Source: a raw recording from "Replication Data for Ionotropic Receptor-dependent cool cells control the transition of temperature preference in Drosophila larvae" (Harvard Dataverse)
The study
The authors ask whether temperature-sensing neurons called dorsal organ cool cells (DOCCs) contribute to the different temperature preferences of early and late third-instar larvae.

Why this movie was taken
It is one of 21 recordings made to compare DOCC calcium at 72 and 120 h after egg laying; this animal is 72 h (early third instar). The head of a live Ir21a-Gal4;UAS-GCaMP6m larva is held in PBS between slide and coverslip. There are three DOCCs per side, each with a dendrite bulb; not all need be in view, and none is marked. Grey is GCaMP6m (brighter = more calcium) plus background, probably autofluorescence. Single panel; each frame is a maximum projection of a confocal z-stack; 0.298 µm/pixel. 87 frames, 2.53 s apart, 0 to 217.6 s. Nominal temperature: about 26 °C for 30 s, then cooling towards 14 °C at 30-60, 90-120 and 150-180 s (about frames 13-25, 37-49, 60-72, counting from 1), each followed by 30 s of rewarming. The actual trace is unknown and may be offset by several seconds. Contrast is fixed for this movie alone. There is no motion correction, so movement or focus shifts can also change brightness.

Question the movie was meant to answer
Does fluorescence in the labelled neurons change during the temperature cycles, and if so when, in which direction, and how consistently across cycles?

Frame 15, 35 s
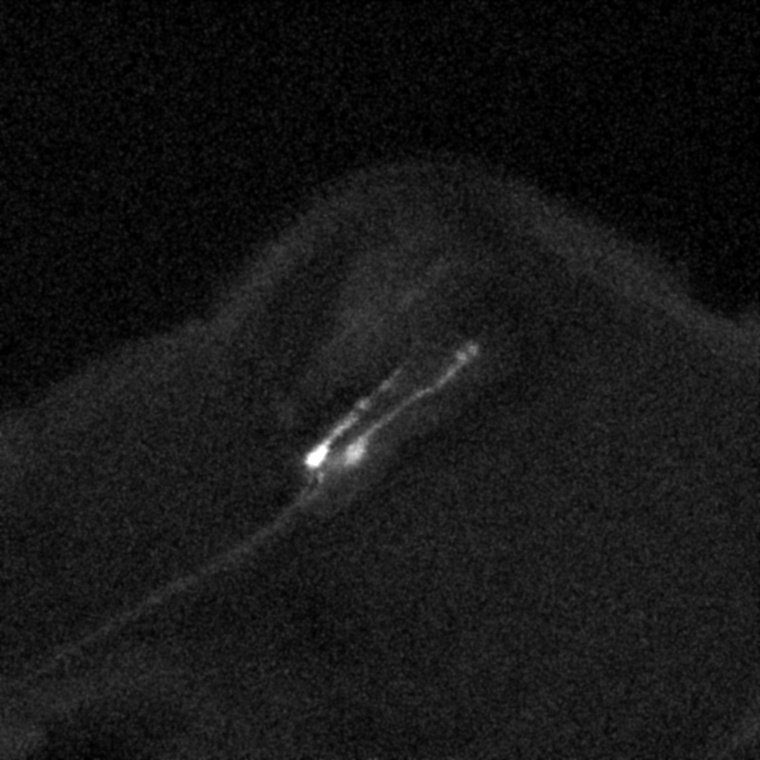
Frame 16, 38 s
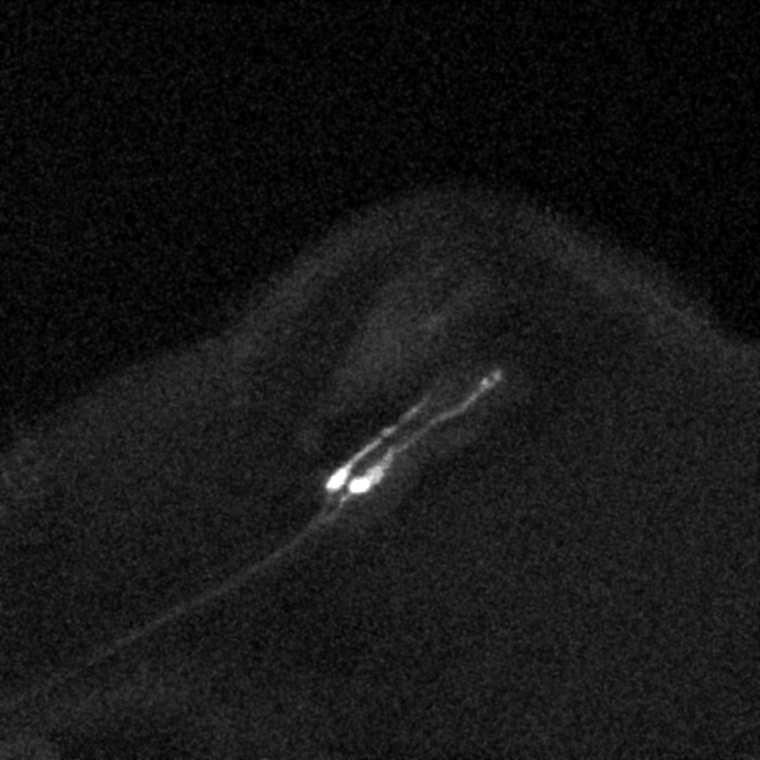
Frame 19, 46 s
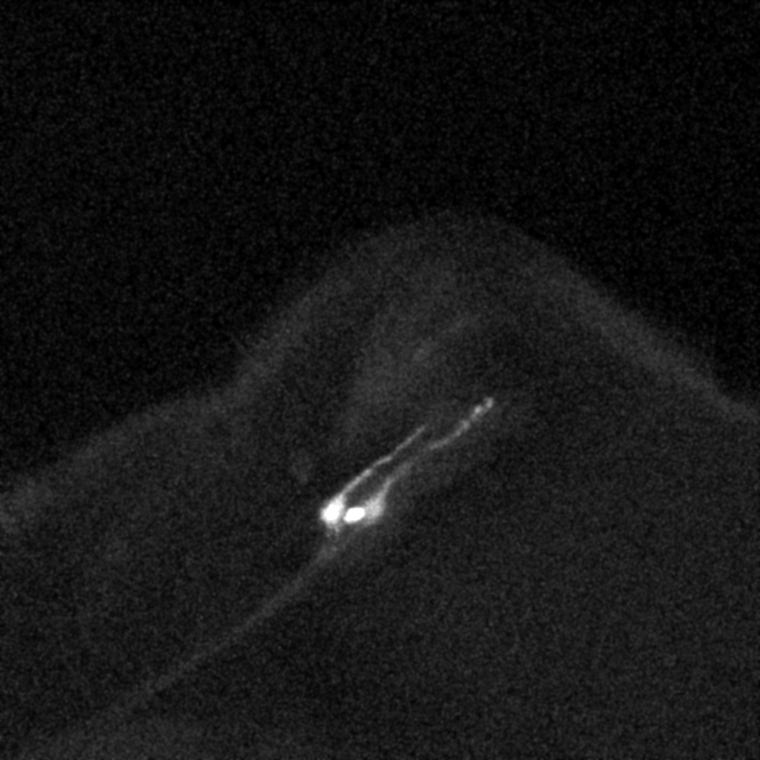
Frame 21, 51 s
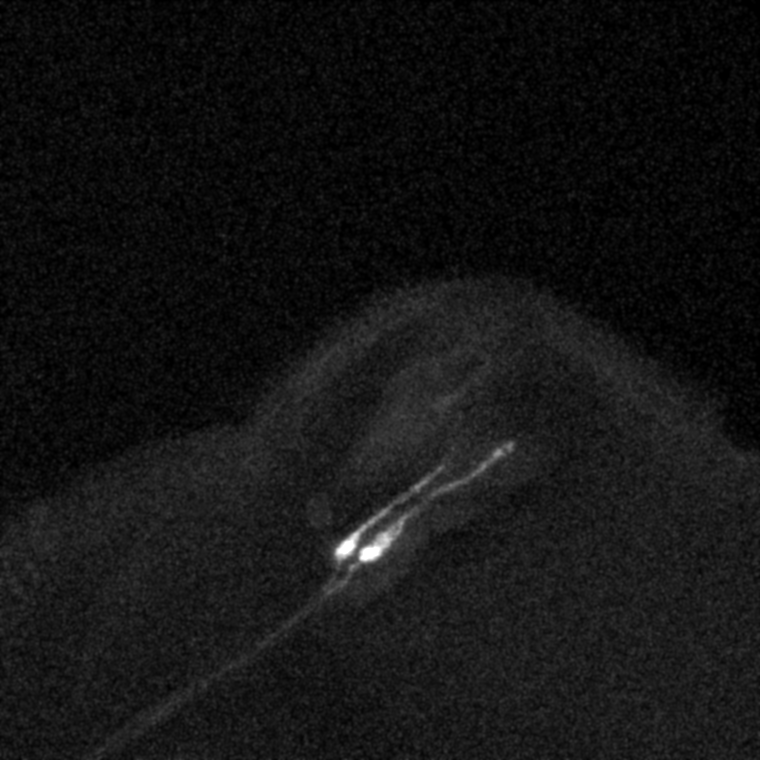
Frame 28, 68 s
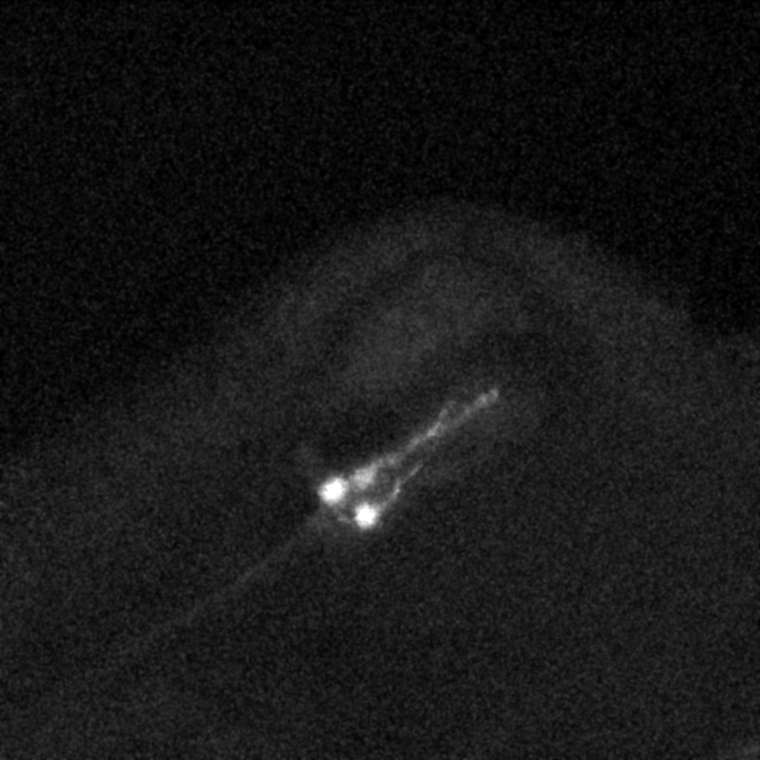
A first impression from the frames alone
The head makes a large excursion in every temperature cycle, and its turning points could serve as an in-frame clock for the missing temperature trace. Seen: in each nominal cooling the head tip moves one way (35-61, 99-116, 159-180 s), and in each rewarming it reverses and returns (68-91, 124-142, 185-205 s), by very roughly a quarter of the field. This repeatedly carries the opposite cluster in and out of view. The reversals lie within a few seconds of nominal 60, 120 and 180 s, while the calcium falls come later. The notes treat most movements as separate nuisances. Inference: either the cooling stage and coverslip expand and contract, so displacement is a crude thermometer, or the larva makes a repeatable postural response. Movement alone does not brighten the cells: the head shifts at 18-28 s and again at 210-218 s with no rise. The coupling matters both as a possible artefact and as timing information.

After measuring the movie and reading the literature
Some held fly larvae withdraw heads when cooled
In three of six recordings the head of the held larva draws back by about 30-80 micrometres at each cooling and pushes out again on rewarming, and in the one recording with marks that test it the slide hardly moves, but whether muscle or passive squeezing causes this is untested, and the other three larvae move too little for it to serve as a clock.

What cannot be tested comes first: there is no dead larva, no bead, no muscle signal and no temperature trace, so the cause of the movement stays inferred.

What is seen is clear. In the main movie the head tip draws back 45, 78 and 49 um in the three coolings and returns each time, turning at 58, 119 and 177 s. The somata inside move nearly as far, so an outline shifting in the maximum projection is not the explanation. The axial course follows the nominal schedule (r 0.91, p about 0.0003 against simple surrogates). The sideways part is not regular, and the head had swept 79 um sideways before any cooling, with flat calcium.

This is not a rule for all larvae. Large withdrawals occur in 3 of 6 animals, in all 9 of their coolings. Two others move 2-8 um along the body, mostly sideways, and one stays within 1 um after its first cycle.

Is it the stage? In the one movie with marks in the bath, 1524_21a120, they move about 3 um while the head moves 28-36 um in the same direction, about 4% by slope. In 1511_21a120 the head is nearly still in cycles 2 and 3 although its cells respond. Rigid travel is therefore unlikely as the main cause, though the main movie itself has no fixed mark.

Muscular withdrawal is the leading account. Larvae contract head and tail at 10 C or below, and class III neurons half-activate between 24 and 14 C in slow cooling. But passive squeezing is a real rival, because the cooler rests on the slide above the larva and a smooth, temperature-like course suits it. Measurements that could have shown tissue shortening did not: cone width was unchanged and two beads in 6_1544 kept their spacing. Tooth rows that refold in 1524 could also reflect focus.

The clock idea is weak. It would work in half the animals at most, turning points wander by several seconds, and calcium onset is sharper. The claim that calcium falls after the head turns holds for the bright pixels (5-8 s), but these are clipped; dimmer pixels are 25% down before the head turns. The order is unsettled.

For the source study, hand-drawn regions must follow the head, since displacement and calcium correlate at 0.70 in the main movie. The calcium rise itself survives, as 1511 shows it without movement. The passages read do not report the movement. The nearest opened paper is PMC6306221; what is left as new is a withdrawal at milder, slower cooling in some held larvae, with its cause open.

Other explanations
1. Rigid slide, coverslip or stage travel: against it, spots in 1 of 1 movie that has them (4% of head motion) and a nearly still larva under the same schedule. About 5% as main cause; not directly tested in the main movie.
2. Passive squeezing, or fluid or bubble flow, as the cooler lies on the slide over the larva: could give varying size and direction, and fits the steady temperature-like course (r 0.91). Against: brief onset jerks in 6_1544 and spontaneous sweeps. Bath particles to test flow could not be tracked. About 25%.
3. Spontaneous movement matching the schedule by chance: p about 0.0003, 0.0003 and 0.0007 in main, 1319 and 1524; weak (0.01-0.08) in the other three. About 3% for the three large movers; the sideways part in the main movie may be partly this.
4. Projection or focus: a maximum projection with shifting depth could move the apparent cuticle edge, but somata inside move by nearly the same amount. Not the main cause.
5. DOCC calcium drives the withdrawal: 1511 has calcium without movement and in 6_1544 the head moves before the calcium half-rise in 2 of 3 cycles and well before in the third. Not supported as one-to-one.

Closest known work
Nearest: PMC6306221 (opened, passages), head and tail contraction to a 10 C probe. Same: cold makes the head withdraw. Differs: free larvae, acute local cold.
PMC12165694 (opened, passages): the same contraction at <=10 C, defined as 10% area loss, with circuit and muscles.
PMC9358291 (opened, passages): in slow cooling class III neurons half-activate at 24-14 C; movement at 14 C not in the passages read.
PMC9904763 (opened, passages): class III firing at 20, 15, 10 C; behaviour at 10 C.
PMC10641456 (opened, passages): larval cool-cell imaging, notes head distortion and difficulty immobilizing large larvae.
PMC11459462 and PMC4851551 (opened, passages): DOCC imaging, no such movement in passages returned.
Left as new: only that a head withdrawal follows slow, nominal 26-14 C cycles in some held larvae. Turner et al. 2016, the original paper, was not opened.

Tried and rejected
Template tracking of the main head slipped by tens of um and the first soma tracker failed in cycle 2; replaced by the apex and a soma search tied to it. That search depends on the apex to within its window, so it is not fully independent. Calcium in 1524 unusable because bright cuticle enters the box. Bath-particle search found noise. Cone width showed no clear change: 69, 71, 74 um warm, 67, 70, 69 um cool. Second landmark in 1319 unreliable; unclipped calcium falls before the head reverses.

